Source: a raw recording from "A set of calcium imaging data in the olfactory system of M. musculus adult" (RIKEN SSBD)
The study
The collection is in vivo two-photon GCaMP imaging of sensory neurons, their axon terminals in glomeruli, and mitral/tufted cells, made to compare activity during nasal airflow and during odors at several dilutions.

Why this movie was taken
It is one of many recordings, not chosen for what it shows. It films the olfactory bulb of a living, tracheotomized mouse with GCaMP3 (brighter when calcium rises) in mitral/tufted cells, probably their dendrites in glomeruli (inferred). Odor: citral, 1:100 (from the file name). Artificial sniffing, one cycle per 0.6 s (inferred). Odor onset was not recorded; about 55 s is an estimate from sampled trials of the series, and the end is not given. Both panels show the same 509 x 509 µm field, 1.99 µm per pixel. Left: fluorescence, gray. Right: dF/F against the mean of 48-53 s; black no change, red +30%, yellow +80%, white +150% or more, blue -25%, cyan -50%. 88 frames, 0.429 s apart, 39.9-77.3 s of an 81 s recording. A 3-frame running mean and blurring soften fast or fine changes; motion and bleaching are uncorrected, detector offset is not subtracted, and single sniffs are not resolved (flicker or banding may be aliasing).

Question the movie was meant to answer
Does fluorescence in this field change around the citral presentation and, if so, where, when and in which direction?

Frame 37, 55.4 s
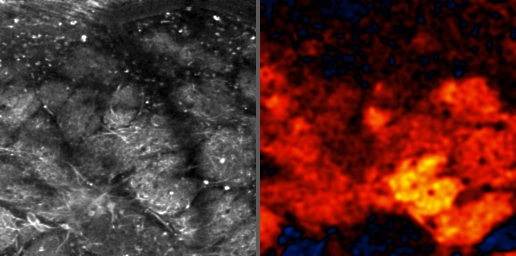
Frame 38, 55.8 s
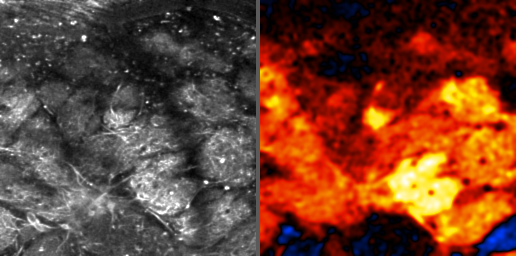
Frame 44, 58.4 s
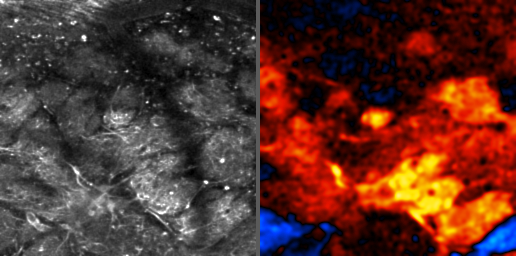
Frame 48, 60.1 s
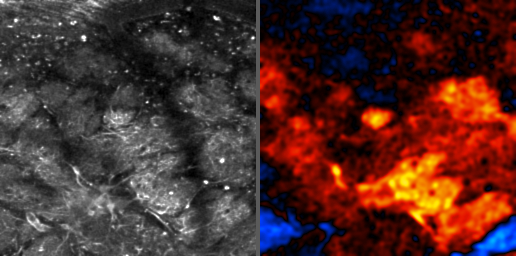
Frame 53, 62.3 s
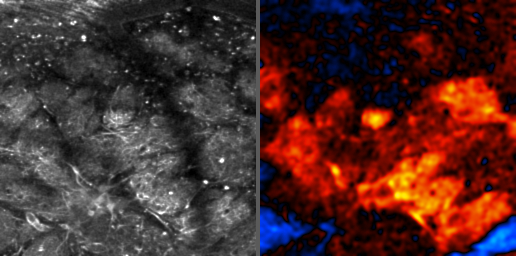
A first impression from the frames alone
Sharply bordered glomerular suppression lasts as long as neighbouring excitation, and one corner then overshoots. Seen: the corner beyond the co-leading area is dimming by 55.4-55.8 s, after its neighbours rise. It deepens to nearly -30% by 58.4 s and holds with almost no fading while the excited glomeruli lose half or more of their signal. It returns to about zero within roughly 0.9 s at 67.4-68.3 s and overshoots to about +10% by 70 s. The other corner reaches about -20%. Known: juxtaglomerular interneurons can inhibit both axon terminals and mitral/tufted dendrites. Inference: suppression that does not weaken with its neighbours' excitation is either saturated or does not come from them, for example a fall in airflow-driven or tonic sensory input. A fall this large also implies substantial tonic calcium beforehand.

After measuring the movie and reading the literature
Odor silences airflow-linked activity in two corner territories
While citral excites most of this patch of one mouse's olfactory bulb, two corner territories drop below their resting brightness for the whole odor period and also lose most of a small rhythm that matches the artificial sniffing, in both of the two trials available, though what switches them off is not tested.

First, what could not be tested: there is no blank-air trial, static channel, terminal imaging, drug, second odor or breathing trace. Everything comes from two trials of one field, so cause and generality are open.

Citral brightens most of this field of mitral/tufted dendrites, but two lower-corner territories dim, in 2 of 2 trials. Measured with masks taken from the other trial, the lower-right one holds at -37 to -40% and the lower-left at -19 to -25%. The right corner's plateau is flat; the left fades by 13-15%. Strong neighbours end at 0.42 of their peak, but most of that loss is the early peak, and the glomerulus touching the right corner fades only 5-20% afterwards. So the reader's contrast is real but overstated. Overshoot occurs in 1 of 2 territories, in both trials (+11%, +8.5%), and deep inside the border, but the neighbour is raised then too. The left corner first rises, clearly in one trial only.

Motion, bleaching, blood flow and row-wise detector effects fit poorly: drift outlasts recovery, pixels on the same rows do not dim, and the border spans about 20 um. No clean static reference lies in the right corner. Averaging over three frames blurs timing and shrinks fast ripples, but equally before and during odor.

The reader inferred tonic calcium beforehand. A 0.6 s sniff sampled every 0.429 s should appear as a 0.66 Hz ripple. Both corners have it, and odor cuts it about fourfold; after odor it returns. Relative to the dimmed local signal the loss in the right corner is about 2.4-fold. Across the field, ripple more than halves in 4 of 4 dimmed boxes per trial (all in these two territories), against 0 of 37 and 1 of 47 others, and typically grows in excited boxes. The airflow itself therefore did not stop. That the ripple is sniffing rests on frequency alone.

The plainest reading is that ongoing, partly airflow-linked activity is mostly removed and the right corner sits near a floor. Against a complete floor, about a quarter of the ripple remains; its phase resembles the bright neighbour's, which hints at spilled light. Near a floor, a flat plateau cannot tell inhibition by neighbours from lost sensory input. I rate these equal.

Suppressed mitral/tufted glomeruli beside excited ones are published (PMC11908152), as is suppressed calcium with suppressed glutamate (PMC8059884); tonic airflow-linked activity as background for decreases has been proposed (PMC13116878). What is left as new is the measured loss of sniff-frequency modulation, and it is expected. The likely source, Iwata et al. 2017, could not be opened.

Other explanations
1. Lateral inhibition of mitral/tufted dendrites, saturated. For: starts within about one frame of the neighbours' rise, ends with them; published for such glomeruli; BL rises then falls in main. Against: does not track neighbours in the plateau (frame correlation 0.00 main, 0.63 second), though a floor explains this; BL's early rise is weak in the second trial. About 45%.
2. Less sensory input to these glomeruli. For: ripple lost; suppressed M/T calcium usually came with suppressed glutamate in PMC8059884. Against: inhibition after the synapse would erase it too; terminals not imaged. About 45%.
3. Global loss of airflow. Against: ripple rises elsewhere in the same frames. Under 3%.
4. Motion, focus, bleaching or line-wise baseline. Against: drift persists after recovery; bottom-middle pixels on the same rows do not dim; repeats. For: no static reference in BR. Under 5%.
5. Blood-flow absorption. Against: fall within 1 s, recovery in 1-1.5 s, 20 um border, selective ripple loss. Under 5%.
6. Ripple is breathing movement or laser flicker. Against: near absent in bottom middle before odor; moves oppositely by territory. About 7%.
7. Display processing. The running mean attenuates the ripple to 19% and blurs timing, but equally before and during odor; gamma was inverted; a fixed black level could scale depths but not create a sign or remove a ripple. The excerpt (39.9-77.3 s) cannot create the fall but limits late recovery. Depth values are therefore approximate.
8. Overshoot is a general post-odor rise or spill. It persists deep inside BR, but the neighbour is also raised; open, about 35%.

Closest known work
Nearest opened: PMC11908152 (passages): two-photon calcium imaging of M/T glomeruli in awake mice; exclusively suppressed glomeruli beside excited ones, suppression growing with excitation across concentrations and fitted with a sigmoid. Same: suppressed M/T glomeruli during odor. Left as new: the measured loss of sniff-frequency modulation in suppressed territories, not seen in the passages read.
PMC8059884 (opened passages): glutamate and M/T calcium in the same glomeruli; suppressive calcium rare under anesthesia (1.8% of pairs), nearly always with suppressed glutamate; argues for lost excitatory drive. Differs: other sensors and odors, shorter odor.
PMC6597857 (opened passages): artificial inhalation; cites about a third of M/T cells suppressed by odor; detection depends on baseline activity.
PMC13116878 (opened passages): tonic airflow-linked basal glomerular activity, proposed to permit graded decreases.
PMC7335155 (opened passages): inhibitory responses in sensory terminals and somata.
PMC7378796 (opened passages): sniff-locking in calcium signals.
PMC12236928 (opened passages): later M/T responses suppressed by earlier-activated glomeruli.
PMC3610170 (opened passages): M/T glomerular imaging and sniffing; no matching suppression in the passages read.
Inagaki et al. 2020 is cited in a check for receptor-level inhibition; not found or opened.

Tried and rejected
Pixelwise correlation of dimming with total baseline variability: weak and positive (rho 0.12, 0.06); not used, because low-brightness vessel shadows dominate variance. Idea that only suppressed corners carry baseline ripple: rejected; 37 and 47 other boxes carry it and are not suppressed by over 10%. Mild dimming at the top (-6 to -9%) shows no comparable ripple loss: overlapping-box ratios 0.8-1.9. One non-suppressed box (-4.7%) in the second trial also lost half its ripple. Fall time constants (BR 0.91, 0.78 s) against offset decay of excited glomeruli (0.01-0.85 s): unstable, not used. Flat plateau as proof that neighbours are not the source: rejected as an inference.

